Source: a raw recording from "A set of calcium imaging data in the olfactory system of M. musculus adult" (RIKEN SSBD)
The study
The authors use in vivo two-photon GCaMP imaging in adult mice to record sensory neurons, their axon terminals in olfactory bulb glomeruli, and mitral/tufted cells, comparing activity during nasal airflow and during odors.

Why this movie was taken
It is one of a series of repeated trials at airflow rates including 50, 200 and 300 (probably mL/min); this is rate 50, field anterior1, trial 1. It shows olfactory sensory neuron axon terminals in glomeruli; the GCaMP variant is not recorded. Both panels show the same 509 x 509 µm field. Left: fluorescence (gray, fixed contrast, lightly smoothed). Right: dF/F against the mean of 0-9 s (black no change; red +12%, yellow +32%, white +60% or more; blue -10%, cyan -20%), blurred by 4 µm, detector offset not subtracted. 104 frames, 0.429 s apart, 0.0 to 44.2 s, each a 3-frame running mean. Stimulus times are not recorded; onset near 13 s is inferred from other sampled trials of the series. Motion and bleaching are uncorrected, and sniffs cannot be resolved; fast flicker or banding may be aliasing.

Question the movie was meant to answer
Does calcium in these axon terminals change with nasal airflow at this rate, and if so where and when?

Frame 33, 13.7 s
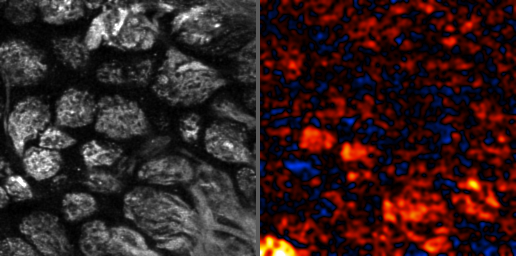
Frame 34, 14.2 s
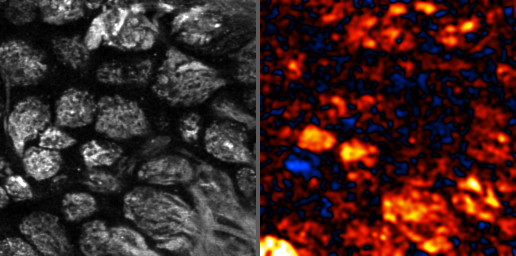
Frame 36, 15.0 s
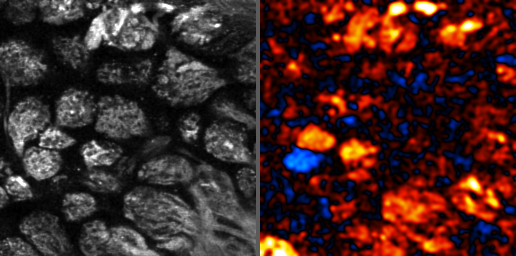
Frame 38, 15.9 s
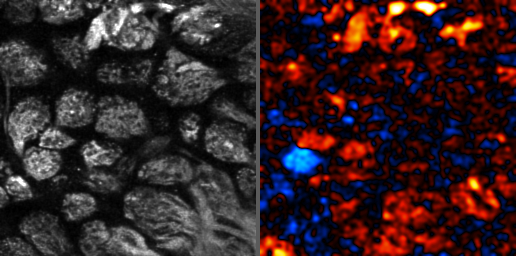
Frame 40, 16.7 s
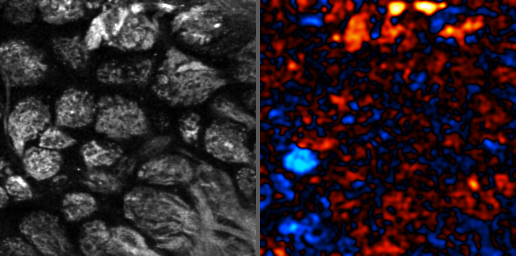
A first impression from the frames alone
Axon terminals change sign from excitation to suppression, with the dip deepening after the burst. Seen: the oval rises among the first sites at 13.3-13.7 s, is slightly below rest at 16.7 s, is deepest near 22.7 s, and recovers later. Notes report that at rate 200 its dip deepens only after the excitation of the corner glomerulus ends. Inference: this fits a pause in tonic firing once drive falls, or activity-triggered presynaptic inhibition whose calcium effect is masked during drive. The two should scale differently with burst size and stimulus duration.

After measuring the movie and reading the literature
Airflow briefly excites, then quiets, one glomerulus
When air flows gently through a mouse's nose, one small patch of smell-nerve endings brightens for about two seconds and then dims for about ten, in three of three gentle-flow recordings, but the dimming does not grow with the size of the brightening.

What cannot be decided comes first. These movies cannot tell whether one set of axons reverses sign or two sets overlap at one site. A held-out test went against my first reading: pixels that rise most in the other trials dip about as deeply as the rest in 3 of 3 rate-50 trials. My claim that the core has no burst depended on the surrounding ring; against its quiet half, a +4 to +14% burst remains in 6 of 6 trials (12-17 px ring).

The event itself is real. The oval rises to +30% at 14.2 s, returns to rest by about 16 s, sinks to -25% at 22.3 s and recovers by 38-44 s. The dip is about twice the deepest pre-stimulus value among same-size bright patches, and local movement is 0.04 px or less. It dips in the main movie and 4 of 5 others; 300_1 shows only a weak undershoot. Averaging three frames and blurring mix neighbours but cannot make a ten-second dip; a local focus change is not excluded.

Both proposed mechanisms tie the dip to the preceding burst. The trials do not. At 300 the core stays up 36-40% for about ten seconds and then falls only to -11%, against -30 to -40% at rate 50. In 50_3 a -30% dip follows a barely detectable core burst. Six trials show no positive scaling. This rests on one 300 trial, so a rebound pause or triggered presynaptic inhibition is unlikely, not excluded.

In 2 of 2 rate-200 trials the core is already 10-23% below rest during flow with every ring tried, and falls to 21-30% below afterwards. Part of the late deepening is thus excitation switching off, but some remains. Airflow probably ends near 24 s, from a step in 3 of 3 trials at 200 and 300; no step is detectable at 50. That the rate-50 dip lies within airflow is inferred.

I favour, at about 45%, a tonically bright bundle that airflow suppresses, like the neighbour that only dips in 6 of 6 trials, overlapped by excited fibres. The rise is uneven in 5 of 6 trials and hollow in maps. One population with flow-dependent sign is close behind at 35%. A linear sum fails to predict 300 well.

Suppressed OSN terminals are known with odors (PMC7335155), and airflow-shaped basal activity is known (PMC13116878). What may be new is the rate-dependent sign at one site; the likely source paper was not available.

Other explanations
1. One axon population whose sign depends on flow. About 35%. For: same pixels rise and dip; core +36-40% at 300 without ring correction. Against: hollow rise. Only one 300 trial, with lowest oval baseline (1.45 against 1.58-1.82 at rate 50), so session order or plane is confounded.
2. Post-burst pause or adaptation undershoot in the same axons. About 10%. For: same pixels; the corner glomerulus undershoots by 5 to 12% at rate 50. Against: dip depth falls rather than grows after the largest excitation (core -11% at 300, -30 to -40% at 50); 50_3 has a -30% dip after a +11% core burst (sd 4.8).
3. Burst-triggered presynaptic inhibition (GABA-B, dopamine). About 5%. Against: no positive scaling; Spearman of signed dip with core burst 0.26 (p 0.62), with striated drive 0.66 (p 0.16), n=6. n=6 is too small to exclude weak scaling, and saturation would hide it. No drug test possible. Lateral inhibition is untested and could cause the suppression.
4. Artefact of imaging or processing. About 5%. Motion, gain and noise argued against above; a local z change is not excluded. The 3-frame mean (about 1.3 s) and 4 um blur can smear and mix neighbours, blurring burst and rim, but cannot produce a ten-second dip below baseline. Background offset and out-of-focus light can change percentages and create the apparent core rise. All numbers come from gamma-coded 8-bit frames, not raw data.
Airflow end: a field-wide step at 23.8-24.2 s occurs in 3 of 3 trials at 200/300 and is not above the pre-stimulus range in 3 of 3 at 50. That the rate-50 dip lies within airflow is therefore inferred.

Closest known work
Nearest opened: PMC7335155 (passages): OSN axon terminals and somata in mice; reports inhibitory responses, more easily detected in glomeruli, and discusses GABA-B effects. Same: suppressed OSN terminals. Differs: odors at constant 100 mL/min air.
PMC13116878 (passages): basal glomerular activity partly from endogenous and airflow-evoked OSN firing, allowing graded decreases; cites Iwata 2017 for airflow responses in about 50% of glomeruli. Differs: no burst-then-dip in passages read.
Left as possibly new: one site with rise then dip at low flow and sustained excitation at 300, with no positive scaling of dip to burst.
PMC7378796 (passages): sniff-locked OSN inputs; no slow suppression in passages read.
PMC11021479 (passages): passages returned concern suppressed cortical boutons, not OSNs.
PMC9352350 (passages): nothing on OSN suppression returned.
PMC5676773 and PMC4994068 (abstracts only): fly OSN inhibition; fly presynaptic GABA receptors.
PMC7443284: not in the open collection.

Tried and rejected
Motion, gain and noise as causes. Positive scaling of dip with burst. Linear sum of striated drive and tonic-glomerulus suppression (held-out 300 R2 0.34; corner version -0.15). My own first claim that the core has no burst: it held with one mixed ring but not with a quiet half-ring, so it is withdrawn. Two-map unmixing is descriptive, its maps coming from 300_1, 50_2 and 50_3. Not possible here: z-stack, logged airflow, duration changes, drugs, raw data. Ten searches used.

